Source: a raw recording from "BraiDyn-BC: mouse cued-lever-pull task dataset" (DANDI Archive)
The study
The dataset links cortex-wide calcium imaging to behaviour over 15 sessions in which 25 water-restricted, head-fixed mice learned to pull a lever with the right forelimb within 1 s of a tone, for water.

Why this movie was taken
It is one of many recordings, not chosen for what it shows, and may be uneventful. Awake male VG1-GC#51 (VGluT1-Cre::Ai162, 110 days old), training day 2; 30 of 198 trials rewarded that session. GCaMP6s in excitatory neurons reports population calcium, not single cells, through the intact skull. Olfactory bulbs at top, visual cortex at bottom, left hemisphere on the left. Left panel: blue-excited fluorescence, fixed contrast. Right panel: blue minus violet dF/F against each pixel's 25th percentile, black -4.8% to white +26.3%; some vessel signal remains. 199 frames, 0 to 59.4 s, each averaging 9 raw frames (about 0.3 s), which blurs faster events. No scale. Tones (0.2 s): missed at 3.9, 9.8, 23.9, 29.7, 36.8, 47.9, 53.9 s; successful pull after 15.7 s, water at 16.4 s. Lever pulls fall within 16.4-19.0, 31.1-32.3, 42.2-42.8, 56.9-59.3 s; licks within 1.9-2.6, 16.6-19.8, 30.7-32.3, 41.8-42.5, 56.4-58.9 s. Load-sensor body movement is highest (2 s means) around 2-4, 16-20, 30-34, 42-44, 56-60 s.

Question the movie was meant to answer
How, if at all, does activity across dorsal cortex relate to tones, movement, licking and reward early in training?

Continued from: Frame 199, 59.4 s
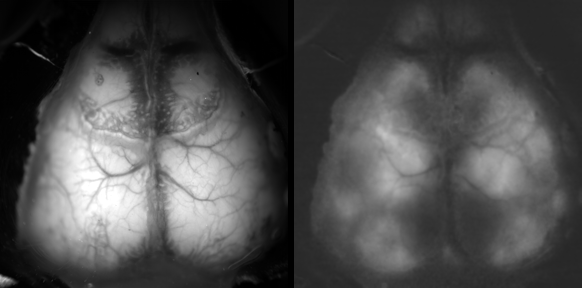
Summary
VGluT1-Cre excitatory neurons report pooled calcium across dorsal cortex, where callosal, thalamic and neuromodulatory connections probably coordinate distant areas. Two patterns alternated. In the first, frontal motor, barrel and visual cortex rose together in both hemispheres in about a dozen abrupt surges, including 0.9, 8.7, 10.5, 13.2, 14.7, 15.6, 27.0, 38.1, 44.7 and 48.6 s, most collapsing within a second and sometimes recurring after only 0.9-1.5 s. Limb somatosensory cortex stayed comparatively low during most of these. During body movement the pattern switched: bilateral limb patches became active near 2-4, 17-20, 31-34, 43 and 56-59 s, while frontal motor and often barrel cortex declined. Touch and proprioceptive feedback probably drove the patches, prolonged by slow GCaMP6s decay, though at 56 s they rose before the first lick or pull. The hemispheres sometimes parted, mainly in posterior cortex (25-26, 28-30, 39.6 and 48.0 s). The surges are equally large in raw fluorescence while a bright structure outside the brain stays constant within about 0.3%, so light or motion does not explain them. Uncorrected blood volume may still exaggerate some lows.

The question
The movie answers partly. Movement has the clearest relation to activity: limb cortex followed the load sensor closely across the minute (r about 0.8 in 2 s bins), with and without water, and near 2 s without a pull; most other cortical areas showed little relation on that scale. Tones bring no consistent response. Broad surges followed three of eight tones by 0.6-0.7 s (10.5, 30.3 and 48.6 s), which is not more than their overall frequency would give by chance, and one-sided visual rises at 24.0 and 48.0 s right after tones did not recur reliably. Averaging over 0.3 s could hide brief responses, and auditory cortex is at or beyond the edge. Licking overlaps with body movement, so it cannot be separated. One rewarded trial (16.4 s) cannot isolate reward, and one session cannot show learning.

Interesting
A broad surge began within about a second before all five movement bouts (0.9, 15.6, 30.3, 41.4 and 55.5 s), against roughly one expected by chance. It may reflect preparation, arousal or early whisking; in other mice widespread activity also precedes movement (PMC8324299). Confidence is low: the window was chosen afterwards, eight surges preceded no bout, and a minute from this mouse on day 5 showed no such excess. Many sessions with whisker and pupil video would test it.

The surges themselves need care. Resting fluctuations are bilaterally symmetric in other mice (PMC10592480), but large, brief, symmetric events above 10% in frontal and lateral cortex, with a 0.5-1 s refractory period, are also a known epileptiform artefact of some GCaMP6 lines (PMC5604087). Similar abrupt surges occurred in this mouse on day 5 but not in another mouse's minute. Whether this line is prone to such events was not established here, and visual and retrosplenial involvement fits less well. Field-potential recording would decide.

Posterior cortex sometimes became active on one side, with the stronger side switching: right at 25.5 and 48.0 s, left at 29.4 and 39.6 s. One-sided visual or whisker input, or local drive, could explain it. Eye and whisker tracking, darkness and callosal silencing would separate these.

The olfactory bulbs brightened around all five movement bouts and outlasted the licks, peaking up to 2 s later (34.8 s). VGluT1-expressing mitral and tufted cells could be responding to sniffing. The association with movement is fairly secure, its neuronal origin less so, since blood could contribute. Respiration recording and a calcium-insensitive fluorophore control would test this.

